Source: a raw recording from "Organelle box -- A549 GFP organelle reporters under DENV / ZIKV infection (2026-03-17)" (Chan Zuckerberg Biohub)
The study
Live A549 human lung adenocarcinoma cells, each well carrying one GFP-tagged organelle marker (NPM1, H2BC21, ACTB, SLC3A2 or G3BP1), were imaged in 3D every 6 h on a spinning-disk confocal in four conditions: two uninfected wells, one with dengue virus and one with Zika virus.

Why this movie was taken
It is one of 9 fields from the dengue well (C5) with the G3BP1 marker; Zika (D5) and uninfected (A5, B5) fields are the comparisons, shown with the same fixed contrast. Nobody chose it for what it shows. Left: GFP-tagged G3BP1, a marker for stress granules, as a maximum projection that may not span the cells' whole depth (gamma 0.7; brightest parts can saturate). Right: label-free phase, one plane, reconstructed from brightfield. No channel reports which cells are infected. Five frames, at 0, 6, 12, 18 and 24 h after the first; filming began a few hours after virus was added (exact delay and dose not given). Scale 0.353 µm per pixel. Cells can move, divide or detach unseen between frames. Bleaching, drift and focus are not corrected. Fields of one well may overlap and are not independent replicates.

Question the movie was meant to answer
Do the distribution and brightness of G3BP1, and the number and appearance of the cells, change over 24 h in a dengue-exposed well, and if so when and in which cells?

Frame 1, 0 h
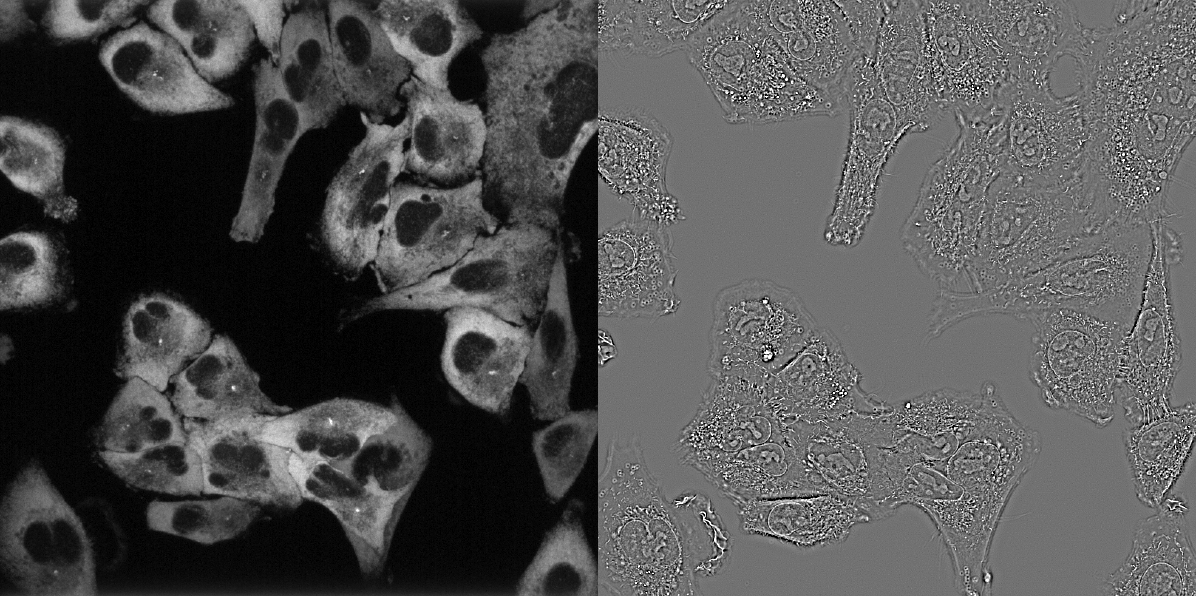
G3BP1 in these A549 cells is almost entirely in its dispersed, unstressed state. It is an RNA-binding protein that normally diffuses through the cytoplasm. When stress kinases such as PKR phosphorylate eIF2α and translation initiation stalls, ribosome-free mRNA accumulates and G3BP1 condenses with it into stress granules. Here it fills the cytoplasm smoothly and is excluded from the nuclei, several of which are lobed or paired.

Many cells carry one or a few tiny G3BP1 foci beside the nucleus, often within a paler juxtanuclear zone. Their low number and fixed location differ from the many scattered granules of a typical stress response; they probably mark a centrosome- or Golgi-associated site, though small granules are possible. Brightness differs between neighbours, likely through expression level and cell thickness: the very large, flat cell is dim.

The phase image shows mostly well-spread cells with intact nuclei and nucleoli, in islands with open space to grow into. One cell holds refractile vacuoles.

Dengue replicates its RNA on remodelled ER membranes. Double-stranded RNA can activate PKR, yet in other work flaviviruses often suppress stress granules, and dengue RNA can bind G3BP1. The film therefore asks whether G3BP1 condenses, redistributes or changes in abundance, and whether cells survive. Nothing yet identifies an infected cell.

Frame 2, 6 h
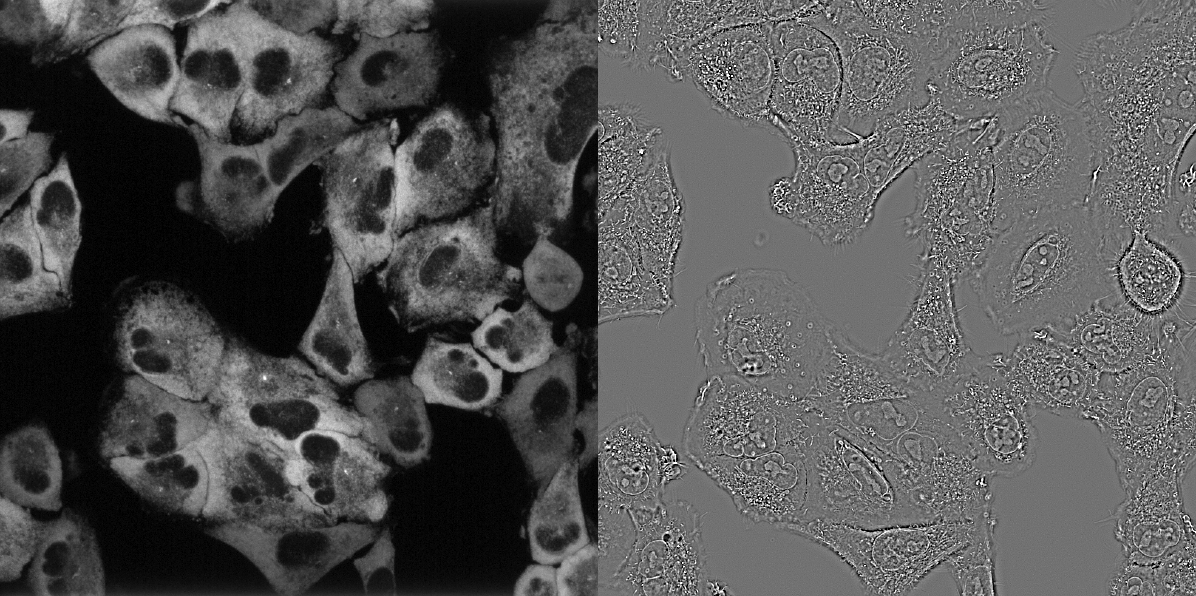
The cells have not mounted a stress-granule response: G3BP1 is still dispersed through the cytoplasm and kept out of interphase nuclei. The sparse juxtanuclear foci persist in many cells even as those cells change shape, which favours a stable perinuclear site over newly formed granules. Either few cells carry much viral RNA yet, or dengue is replicating without triggering condensation or while suppressing it; this field cannot separate these.

The population is moving and dividing, from about 29 to 38 cells in view, partly by entry from outside the field. The elongated cell of the upper group has pulled in its long tail, and a spindle-shaped cell now reaches across the gap toward the lower island, where cells have spread. Beside the large flat cell, one cell has rounded up with spiky attachments. G3BP1 fills it without a nuclear void, leaving only a slightly dimmer band across the middle. This fits metaphase, when the nuclear envelope is gone and the aligned chromosomes exclude cytoplasmic protein. Two small, similarly bright neighbours nearby may be recent daughters. No widespread death is visible.

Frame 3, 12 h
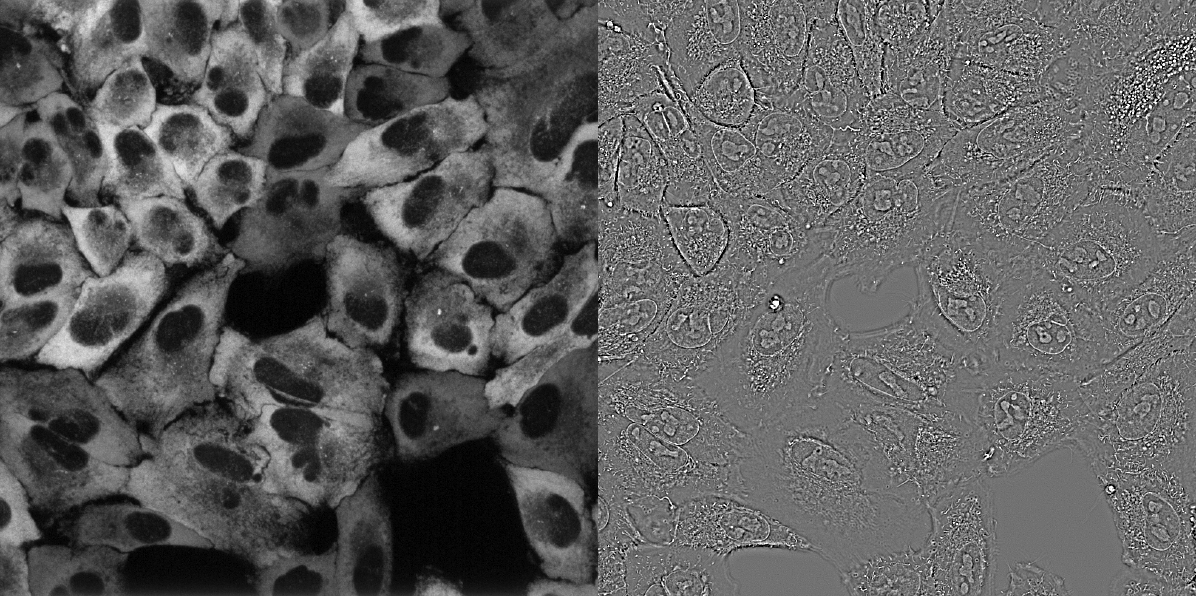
The cells have closed most of the open space, so crowding and migration, not a stress response, dominate this interval. Cell-free area has fallen from about 30% to 9% of the field, and cells in view have risen from about 38 to 48. Many small cells now pack the upper left, probably arriving in part from outside the field. What stays open is a small central hole bordered by the dim upper pair and the lower island, a larger gap at the lower right and a strip along the bottom. A549 cells usually take about a day to double, so division alone could hardly supply this many cells in 6 h; inward migration and spreading probably contributed most.

G3BP1 remains dispersed and largely outside nuclei. Its juxtanuclear foci appear as single dots in some cells and clusters of fine puncta in others, as they already did at 0 h, and strong foci have not increased. That fits an unchanged perinuclear site better than early condensation, though focus affects their visibility.

The rounded cell is gone and spread cells occupy its area, consistent with completed mitosis, though its fate is not traceable. In the large flat cell, phase now shows a dense mass of refractile vesicles near the nucleus, possibly lipid droplets or vacuoles. That is not evidence of infection by itself. Cell loss is not apparent.

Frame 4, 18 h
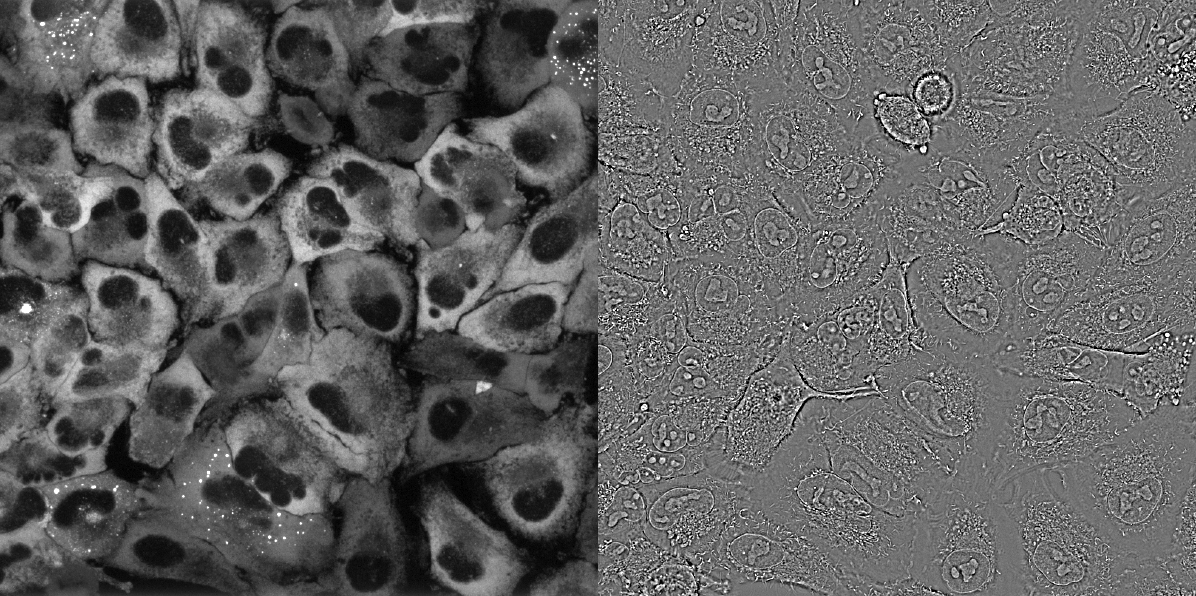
Individual cells have now condensed G3BP1, the first change in this field that looks like a stress-granule response. Only five or six cells, near the upper corners, at the left edge, along the lower left and, weakly, at the centre, carry bright puncta, unlike the earlier fine juxtanuclear foci. In the clearest four the puncta scatter through the cytoplasm and are mostly 0.6 to 1.7 µm wide. Their cytoplasm still holds dispersed G3BP1, so condensation is partial, while most neighbours remain smooth.

This patchiness argues against a uniform stress shared by all cells. Viral RNA activating PKR in individual infected cells is a plausible cause, but nothing identifies infection, and other cell-specific stress remains possible. The granule-bearing cell at the upper right also holds a crowd of refractile vesicles like those in the large flat cell 6 h earlier and may be that cell. Smooth cells could be uninfected, at an earlier stage, or suppressing granules. The few compact, angular bright bodies may be aggregates or debris.

Cells have filled nearly all the remaining gaps, so the population is still spreading. Two adjacent cells are rounded and refractile in phase. In one, G3BP1 fills the cell except for a dim central band, which fits a cell in metaphase; the other shows too little G3BP1 to judge. Widespread death is not apparent, and the granule-bearing cells remain spread.

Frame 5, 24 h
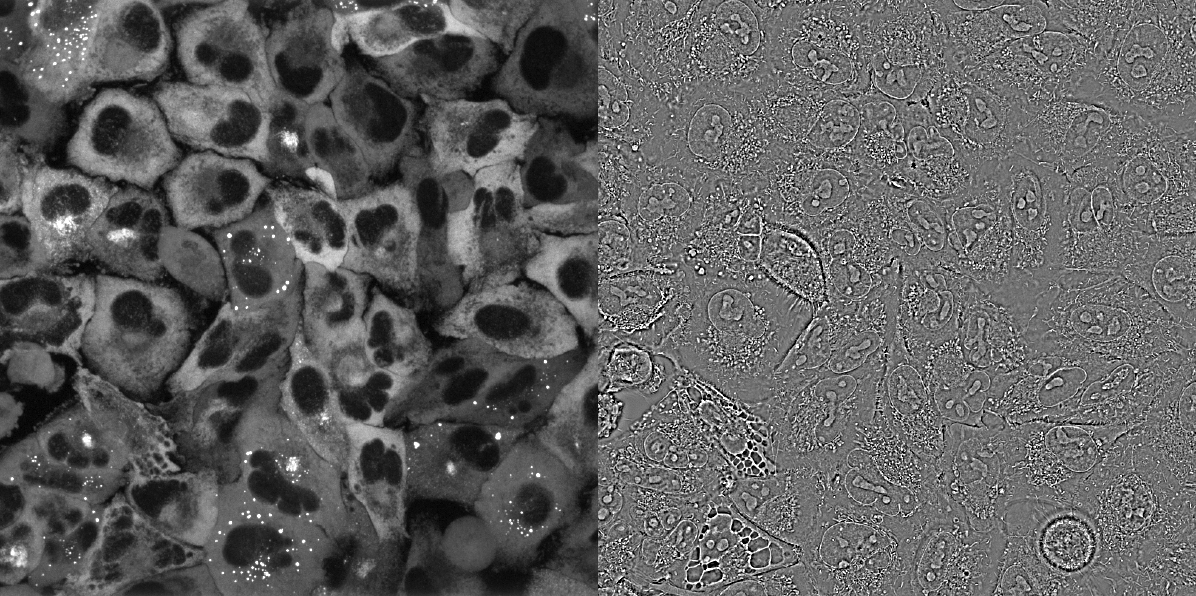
G3BP1 condensation has spread to about 18 of roughly 60 cells and takes two forms, sometimes together. In one, cells carry discrete, round granules scattered through the cytoplasm, as in the central cell and several along the lower part of the field, which fits liquid-like stress granules. In the other, G3BP1 packs into a dense mass on one side of the nucleus, as in two neighbours at the left and one above the centre. The mass is grainy, like many crowded puncta, and some lower cells have both such a mass and scattered granules. So it may be granules gathered near the centrosome, and the two forms may belong to one process. Dengue remodels ER in this same perinuclear zone, so G3BP1 bound to viral RNA, or aggregation, would look similar. Most cells remain smooth, as expected if infection is asynchronous, though infection is still unproven.

Damage is now visible locally. Two cells at lower left are filled with large vacuoles, possibly swollen ER or endosomes, that squeeze G3BP1 into thin strands. Two rounded cells sit by a small reopened gap at the left edge and could be dying. Others look mitotic: a lens-shaped cell left of centre and a smooth sphere at the lower right are filled with G3BP1 and have no nuclear void, so rounding alone is not damage. This field alone cannot show whether dengue is responsible.

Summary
G3BP1 normally stays dispersed in the cytoplasm. When translation initiation stalls, it condenses with untranslated mRNA into stress granules, and viral double-stranded RNA can cause this through PKR. From 0 to 12 h, these cells show no such response: G3BP1 stays smooth and outside interphase nuclei, with only tiny juxtanuclear foci, which uninfected wells share. Meanwhile the cells spread, move and divide, and others enter the field. Cells in view rise from about 29 to 48 by 12 h, too fast for division alone, then more slowly to about 55 and 60; cell-free area falls from about 41% to 9% by 12 h and to a few percent after.

At 18 h, five or six cells carry bright granules among smooth neighbours. By 24 h, about 18 of 60 have condensed G3BP1, as round scattered granules, grainy masses beside the nucleus, or both. Two cells at lower left are heavily vacuolated and a few are rounded, some of them probably in mitosis. Staggered progress of infection would explain this patchy, late onset, though no cell is shown to be infected.

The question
The movie answers partly. G3BP1 distribution clearly changes: it is dispersed at 0, 6 and 12 h, condensed in a few cells by 18 h and in more at 24 h. Onset here falls between 12 and 18 h of filming, in scattered cells and small local groups; a second dengue field and a Zika field already have some by 12 h. Brightness rises locally in condensates, but median cytoplasmic signal does not rise, and its slight fall also occurs in uninfected fields. Cell number rises throughout; vacuolation is evident at 24 h, without widespread loss.

Comparison links condensation to the virus-exposed wells. Three uninfected fields stay essentially smooth to 24 h, apart from one granule-bearing cell at 18 h, so granules are not unique to infection. The Zika field has more than either dengue field. With one dengue and one Zika well and no infection marker, this supports a viral cause but does not prove it. The extent is notable, because studies of dengue-infected Huh7 cells found few or no granules (PMC5225315, PMC4081823); cell type or the G3BP1 tag may matter.

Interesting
1. A granule-bearing cell at the upper left at 18 and 24 h has the same neighbour and is probably the same cell. Its condensation may last for hours, or granules may dissolve and reform: few, sporadically oscillating granules have been reported in dengue-infected Huh7 cells (cited in PMC5225315). Confidence is moderate for identity, low for persistence. Imaging every few minutes, then staining for dsRNA, phospho-eIF2α and TIA1, would test this.

2. At 24 h, granule-bearing cells have a dispersed G3BP1 pool about a fifth dimmer than smooth cells, with wide overlap. Condensation may deplete it, or these cells may be flatter or express less G3BP1. The dimness is moderately supported, its cause is not. Whole-cell integrated intensity, tracked before and after onset, would separate these.

3. The vacuolated cells hold few obvious granules, while most granule-bearing cells lack such vacuoles. Vacuolation may be a separate damage pathway or a later stage after granules dissolve. Confidence is low, with only two cells; none were seen in two uninfected fields inspected. ER and endosome markers, viral antigen staining and frequent tracking would test it.

